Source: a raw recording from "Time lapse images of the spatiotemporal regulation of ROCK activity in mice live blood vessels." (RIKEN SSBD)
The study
Subcutaneous arterioles of living mice were imaged by two-photon microscopy before and after focal laser ablation, used as a model of vasospasm. Mice expressed FRET sensors for ROCK, ERK or PKA, or a calcium sensor in smooth muscle; some were given fasudil, hexamethonium, atropine or PBS.

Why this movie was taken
It is one of several control recordings with the ROCK (Rho kinase) sensor, for comparison with treated mice. Top: grey, total sensor fluorescence (structure, not activity). Bottom: FRET/CFP ratio relative to its baseline, blue 0.8 through green 1.05 to red 1.3 (higher means more ROCK activity), dimmed where signal is weak, grey where a detector saturated. The sensor is not specific to smooth muscle. One optical plane, 145 x 36 µm, 0.284 µm/pixel; 37 frames, 5.01 s apart, 0 to 181 s. Frames 1-10 are baseline; 11-12 are black (no images). Ablation is inferred to fall in this pause; imaging resumes at frame 13 (61 s). The saved target, presumably the ablation site, is 65% across and 67% down the field. No motion or focus correction; the ratio is unreliable in burned tissue and flowing blood, and focus changes can shift it by several percent.

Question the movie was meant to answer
Do vessel shape and ROCK sensor ratio change after focal laser ablation in an arteriole of the control group, and if so where and when?

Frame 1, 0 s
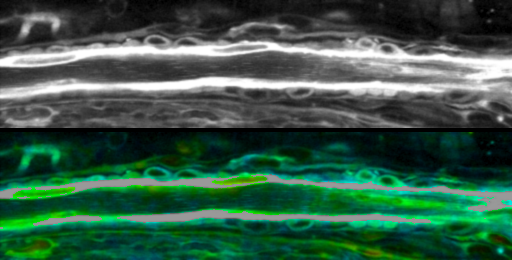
An arteriole cut lengthwise carries blood between two thin walls. The very bright inner lining is probably endothelium: it is continuous, and spindle-shaped, sensor-poor compartments within it, likely nuclei, lie along the flow axis. The small bumps and rings just outside are probably smooth muscle cells, which wrap around the vessel and so appear in cross-section, the rings being cytoplasm around a nucleus. Fibroblast-like and other perivascular cells lie farther out.

In arterioles generally, calcium activates myosin light chain kinase to contract the muscle, while ROCK inhibits myosin phosphatase and so prolongs the contraction. Focal injury of the wall will test whether this vessel constricts and whether ROCK activity rises at the wound or along the wall; the saved target falls on the lower wall, near a row of small muscle profiles.

For now the vessel is uninjured and open, with a smooth lumen roughly 8 µm wide and no local pinch. Fine streaks in the lumen fit moving blood. The muscle profiles sit near or slightly below the reference ratio, with no focus of high ROCK activity. The brightest lining saturates the detector, so its ROCK state is unreadable; toward the right the plane probably grazes the wall, so apparent narrowing there need not be constriction.

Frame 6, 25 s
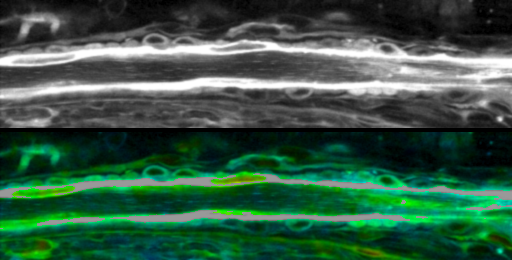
The arteriole holds a steady resting tone over these 25 s. The lumen stays about 8 µm wide where both walls are cleanly cut, no muscle profile bulges or shortens, and streaks of moving blood persist, so flow probably continues.

ROCK activity shows no convincing rise either. The muscle profiles stay near or slightly below the reference ratio, and the few that look a little higher at 25 s, including the row by the target, change no more than a small focus shift could explain. The higher ratio in the nucleus-like compartments of the lining was there from the start, and it is hard to trust in such thin, sensor-poor spaces beside saturated cytoplasm.

The tissue is drifting slightly through the plane, probably with breathing or pulse: the lining signal across the lumen toward the right comes and goes, and one ring-shaped muscle profile on the upper wall now looks filled, as if cut beyond its nucleus. This supports a grazing cut there rather than constriction.

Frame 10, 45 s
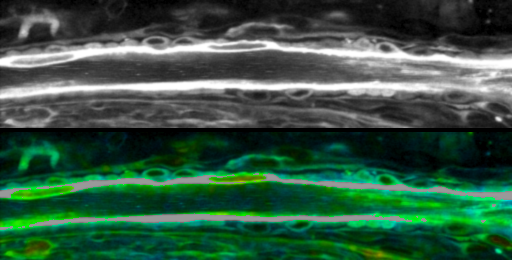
The arteriole reaches the end of its baseline still open and at steady tone. Where both walls are cleanly cut, the lumen keeps its width, about 8-9 µm, and short streaks along its axis show that blood is probably still moving. The three sensor-rich muscle profiles by the target keep their size, spacing and rounded outlines, so these cells show no sign of shortening.

ROCK activity has no rising trend in the muscle. Profiles on both walls remain near or slightly below the reference ratio, and small differences between frames do not build up.

The lining signal over the right part of the lumen strengthens around 30-35 s, then recedes by 45 s without the walls closing in. A dark-centred profile on the lower wall, probably muscle cut through its nucleus, also becomes clearer. Both fit slight tissue movement through the plane, so similar changes after injury should not by themselves be read as constriction or signalling.

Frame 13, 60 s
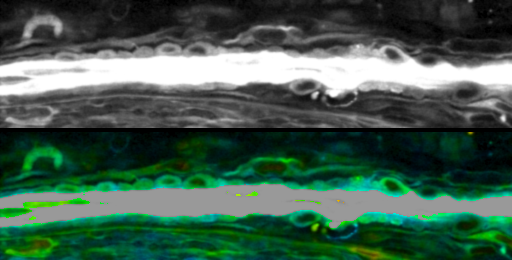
The arteriole has gone into spasm during the imaging gap. Its lumen is no longer visible, and the two linings merge into one saturated band, about 7-8 µm across to the left of the wound and 5-7 µm beyond it, where they spanned about 12 µm and 9-11 µm before. As the wall shortened around its circumference, the endothelium probably crowded and folded inward, leaving only slit-like spaces toward the left. With the blood streaks gone, flow has probably stopped or nearly so. A grazing plane alone fits poorly, because muscle on both sides moved inward by about 2 µm and the upper-wall profiles are now plumper and more rounded, as contracting cells would be. The wall has also slid along its own axis, by almost 4 µm on the left, where it moved toward the wound, and about 2 µm beyond it, while deeper tissue moved much less. The contraction therefore probably pulled lengthwise too.

At the target, bright fragments and a bleb-like ring mark damaged wall, and the neighbouring muscle row is distorted. Narrowing extends well beyond this site, so the contraction probably spread, perhaps through depolarization and calcium entry, which this sensor cannot show.

ROCK activity has at most risen slightly in upper-wall muscle, within what a focus shift could produce. The low-ratio bleb is unreliable.

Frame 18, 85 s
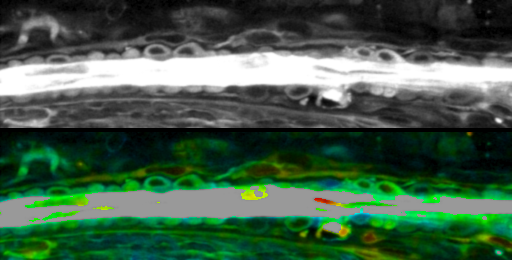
The arteriole stays in spasm: no open lumen or blood streaks return, and left of the wound the lining remains one band about 7-8 µm wide. Just beyond the wound the band first tightens, from about 7 to 6 µm by 75 s, then is slightly wider again at 85 s, perhaps the first loosening. Meanwhile the wall slides back along its axis by 2-4 µm, mostly undoing the lengthwise shift seen at 60 s, while deeper tissue moves less. Muscle profiles become rounder and more separate, as sustained shortening would produce, but neighbouring outlines also change, so the plane has shifted too. Slits beside the wound deepen and may be collapsed lumen or nuclei; their high ratio, bordering saturation, is unreliable.

The clearest ratio rise is outside the muscle. Perivascular cells above the upper wall climb from about 1.00-1.01 at 60 s to 1.10-1.11 at 80 s, and a cell outside the lower wall near the wound also rises. ROCK may be activated there by injury signals, though refocusing could contribute. Most muscle rises only 1-3%, peaking around 75-80 s, but the upper-wall pair just past the wound reaches about 1.04-1.06, up from 0.98.

Patches of muscle just beyond the wound and across the vessel from it instead fall progressively. Damage or loss of sensor function there is as plausible as falling ROCK activity.

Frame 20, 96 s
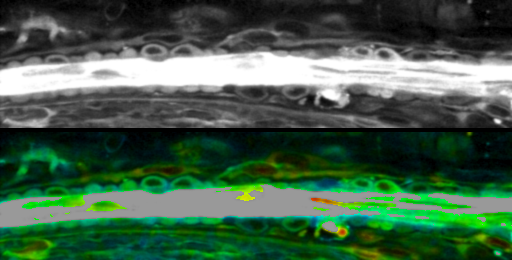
The arteriole begins to loosen beyond the wound while the segment on the left stays shut. Between 85 and 96 s the lining band beyond the injury widens from about 6-7 to 8-9 µm, and muscle on its two walls moves apart by a little over 1 µm while the tissue below hardly moves. This is therefore probably real relaxation, with the dark slits that lengthen there as an opening lumen or parting folds. On the left, the band keeps its 7-8 µm width and the muscle stays crowded against it. No blood streaks return, so flow has probably not resumed. The two sides thus give way at different times, perhaps because muscle tone fell sooner beyond the wound.

A spindle-shaped compartment emerging in the left lining by 90 s is probably an endothelial nucleus entering the plane.

ROCK activity shows no new rise in muscle; on the left the small rise of the preceding interval fades by about 1%, within focus error. The higher ratio in perivascular cells above the vessel persists without spreading. The low-ratio patch across from the wound also persists, but the one just beyond the wound looks weaker, so a steady fall there is less certain. At the wound, the saturated fragment shrinks beside a small, high-ratio bleb, probably debris rather than signalling.

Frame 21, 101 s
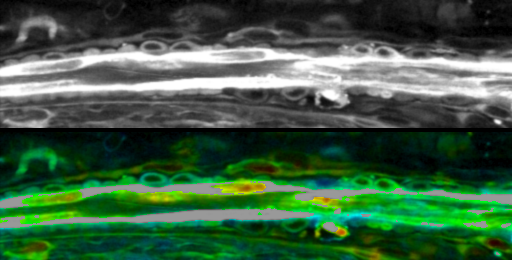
The arteriole reopens abruptly on the left: within one 5 s interval, that segment goes from no visible lumen to a tapered channel about 4-6 µm wide. This is real widening, because the muscle on both walls moves outward by about 1 µm and the lining's outer span grows from roughly 8 to 10-11 µm. The lumen is still narrower than at baseline, so relief from spasm is partial. Such speed suggests blood pressure forcing apart a collapsed lumen as muscle tone fell below a threshold; arterioles in general close when muscle tension exceeds the pressure inside (PMC12941644). Fine streaks inside suggest returning flow.

At the wound the channel ends in bright material, perhaps folded or damaged endothelium or a platelet plug. Beyond it the widening already under way continues: the outer span reaches about 10 µm, although haze still fills much of the space between the linings.

ROCK activity shows no consistent change as the wall gives way: upper-wall muscle on the left stays near 0.99, and individual rings shift by only 1-2% in either direction. The perivascular rise and the low-ratio patch across from the wound persist, and the muscle pair just past the wound stays slightly raised.

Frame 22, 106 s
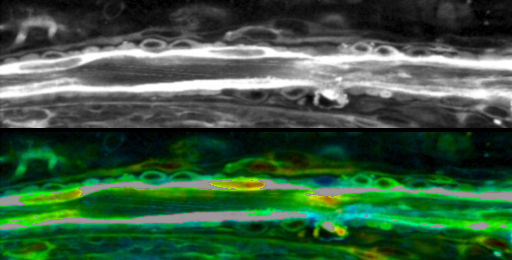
The arteriole keeps dilating on the left side of the wound, where the lumen is now about 6-8 µm wide over its middle part, close to its baseline of about 8 µm. The muscle rings on the upper wall move outward by roughly another 0.5 µm and flatten slightly, while the lining becomes thinner. The bright fold inside the upper wall smooths out, so the crowded endothelium is probably being spread flat by blood pressure as the muscle yields. Several parallel dashed streaks along the channel strengthen the case for returning flow.

Beyond the wound, the space between the linings darkens and the walls continue to part, so the segment that began loosening first is now visibly opening too. Bright material still bridges the channel at the wound, but whether it blocks flow is unclear.

ROCK activity does not fall further as the vessel widens: the left upper-wall rings stay near reference. The perivascular rise also persists. Low ratios in the lining beside the wound are newly readable as saturation recedes, but may reflect damage.

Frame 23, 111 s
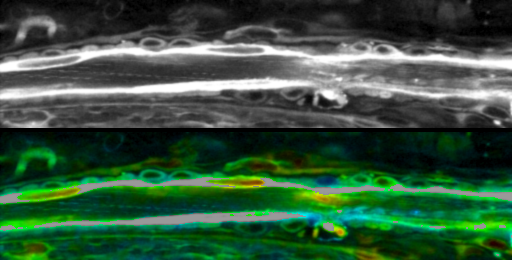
The arteriole's reopening now reaches the end farthest from the wound on the left. There the lumen widens from about 3-4 to 5-6 µm, as a fold of lining on the lower wall flattens almost completely. Nearer the middle of that segment it reaches about 8-9 µm, so baseline width is essentially regained there. Both walls move outward by about half a micrometre while the tissue below shifts less, which supports true dilation. The lining and its nucleus-like compartments also look slightly thinner, as expected if returning pressure stretches the crowded endothelium. Sharper dashed streaks along the channel fit ongoing blood movement.

Beyond the wound the lumen is also darker and clearer, about 7-9 µm wide, with small bright bodies inside that could be blood cells or debris. The bridge at the injury thins to oblique strands, so any obstruction there is probably easing.

ROCK activity shows no matching change: left upper-wall muscle stays near reference and the perivascular rise persists. Relaxation therefore proceeds without a detectable further fall in the ROCK ratio, and lower calcium, unseen here, could explain it.

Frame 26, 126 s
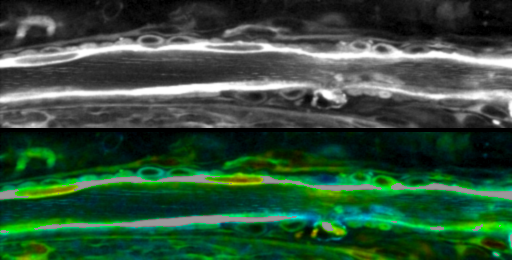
The arteriole keeps dilating, more slowly now, and passes its baseline width. On the left of the injury the lumen reaches about 10 µm in its middle part, clearly above the 8 µm of baseline, and about 7 µm at the far end; the upper lining and its muscle rings move outward together while the tissue below moves less. Streaks of blood fill more of the lumen. The long, nearly continuous ones at 121 s lie near the walls as finely spaced dashes, which fits slower blood at the margin, and dash spacing in the channel stays near 3 µm. Flow is therefore re-established, but the streaks do not show that it has sped up.

At the wound, the material bridging the channel clears from the upper side, leaving a lumpy, pale mass along the lower wall that becomes more distinct just beyond the injury by 121-126 s. It could be a platelet plug held on damaged endothelium, or torn lining. The vessel is probably only partly obstructed there.

Left upper-wall muscle still shows no clear ROCK change beyond focus error. The perivascular ratio above the vessel starts to ease, and the raised cell outside the lower wall falls back close to its level at 60 s. The higher ratio under the upper lining at the wound fades as the bridge clears, so it probably belonged to that material, not to wall signalling.

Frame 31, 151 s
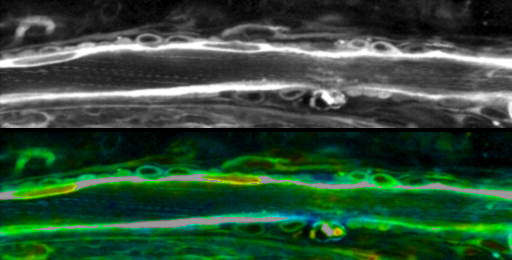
The arteriole has largely finished dilating and is now clearing the injured segment. On the left of the wound the middle of the lumen levels off at about 10-11 µm, roughly a third above baseline. The channel past the injury widens a little more, as its lower lining thins enough to leave saturation.

The pale mass on that lower wall breaks into separate lumps at 131 s, rearranges by 136 s, shrinks over the next 10 s, and by 151 s leaves only a thin layer. Such rapid reshaping favours loosely attached blood cells or platelets eroded by flow over torn lining, though some may have left the plane. Nothing visibly obstructs the channel now, but the lower lining still looks faint and interrupted at the burn, so the wall is probably not repaired.

The mass's low ratio disappears with it, so it was not wall signalling. Left upper-wall muscle sits near reference, within focus error, without renewed constriction. The perivascular ratio is down to about 1.06, having lost roughly 40% of its rise since 80 s, which looks like recovery under way.

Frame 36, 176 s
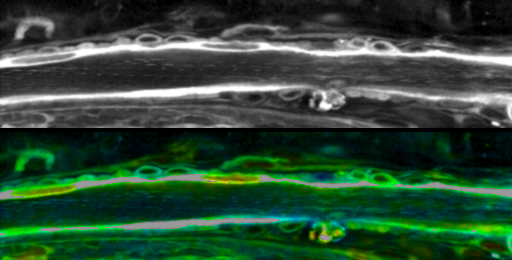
The arteriole stays dilated with no return of spasm, and the main change is at the wound. A small, pale dome appears on the luminal side of the burned lower wall at 161 s and stays there through 176 s. This is probably platelets or another blood cell sticking to exposed or torn lining, so the clearing I described at 151 s was not final. The dome projects only about 2-3 µm, leaving most of the channel free. Just beneath it, the bright burned fragment also shifts and breaks up from 156 s, so the damaged wall itself is still unstable. A faint body beside the lower lining just past the wound at 171 s is gone by 176 s, and could be a passing cell or a shed fragment.

The lumen holds about 11 µm in the middle of the left segment and gains perhaps another micrometre at the far end. Beyond the wound it looks darker as haze recedes, through wider opening or a small plane shift. Dashed streaks persist, so blood still flows; their spacing widens to about 4-5 µm, which would fit somewhat faster flow if they are single particles caught on repeated line scans.

Upper-wall muscle shows no ROCK trend, and the perivascular rise is slightly weaker. The dome's low ratio is unreliable as signalling.

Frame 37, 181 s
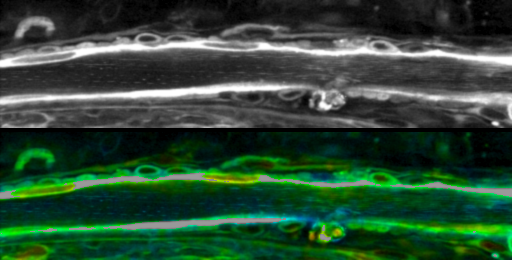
The arteriole ends the recording dilated, while the deposit on its injured lining keeps changing. The low dome at the burn becomes a looser, ragged tuft reaching roughly 4 µm into the lumen, up from about 2-3 µm, and leaning away from the left segment. This would fit platelets or blood cells being added to, or stretched by, flow, but flow direction is not established. A plane shift may contribute, since one muscle ring across from the wound loses its dark centre. Most of the channel stays open, and the lumen holds about 11 µm in the middle of the left segment with blood streaks still present.

ROCK activity shows no new muscle trend. About half of the perivascular rise remains, the low-ratio patch across from the wound persists, and muscle flanking the wound stays a few percent above its baseline. Overall, the spasm found at 61 s began to loosen beyond the wound by about 85-96 s and gave way abruptly on the left at 101 s, without a matching muscle ROCK change detectable there. Calcium-driven tone is a plausible explanation, but a small or out-of-plane ROCK contribution remains possible.

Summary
An arteriole sets its bore through ring-like smooth muscle contracting against blood pressure: calcium drives contraction, and ROCK sustains it by inhibiting myosin phosphatase (PMC12650322). At baseline (0-45 s) this vessel is open, with a lumen about 8 µm wide. By 60 s, after the inferred ablation, the lumen has closed well beyond the wound, the muscle profiles are plumper, and the linings, probably endothelium, form one saturated band. The wall has also slid 2-4 µm along its axis, and slides back by 85 s.

The segment beyond the wound loosens first, widening gradually from about 85 s. The left segment stays shut until 96 s, then opens within one 5 s interval at 101 s, perhaps as pressure overcame falling muscle tone. The middle of the left lumen levels off at 10-11 µm, about a third above baseline. Streaks show that blood moves again. A pale deposit at the burn, possibly platelets, breaks up at 131-151 s and partly re-forms from 161 s. The burned wall still looks damaged at 181 s.

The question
The movie answers partly. Shape change is clear: compare the open vessel at 0 s, spasm at 60 s, loosening beyond the wound at 96 s, the open left segment at 101 s and the wide lumen at 126-181 s. The onset falls in the imaging gap.

ROCK change in muscle is not settled. Left upper-wall muscle rises only about 2%, peaking near 75 s, and is back to baseline by 96 s, before that segment opens. This would fit a small ROCK contribution to the spasm, but focus could cause it. Muscle flanking the wound rises more, about 3-7%, and stays raised to the end. The largest rise is in perivascular cells above the vessel, about 12% between 60 and 80 s, with half of it gone by 181 s. The lining is largely saturated. One vessel cannot establish a group effect, although another control vessel also closed, while one fasudil-treated vessel soon stayed narrow only at its wound.

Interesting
1. Relaxation is uneven: gradual beyond the wound, then abrupt on the left, ending wider than baseline. Arterioles close when muscle tension exceeds the pressure inside (PMC12941644), so each segment may reopen at its own threshold, with metabolites or nitric oxide adding late dilation. I am confident of the order and the widening, but not of the cause. Faster calcium imaging with flow measurement, with and without nitric oxide synthase inhibition, would test this.

2. The deposit at the burn clears, then returns as a dome and a ragged tuft while most of the channel stays open. This could be unstable platelet adhesion to damaged lining; another control vessel builds a larger granular mass at its wound. I am moderately sure it remodels, but its identity is a guess. Platelet labelling, platelet depletion and volume imaging would help.

3. Perivascular cells rise in ratio during the spasm and recover only slowly after the muscle relaxes, while a patch across from the wound stays low. The cells may sense released ATP or stretch; the patch may be damaged. Confidence is low, because focus shifts. Cell-type-specific and ROCK-insensitive sensors, focus-corrected stacks, and fasudil would separate these.

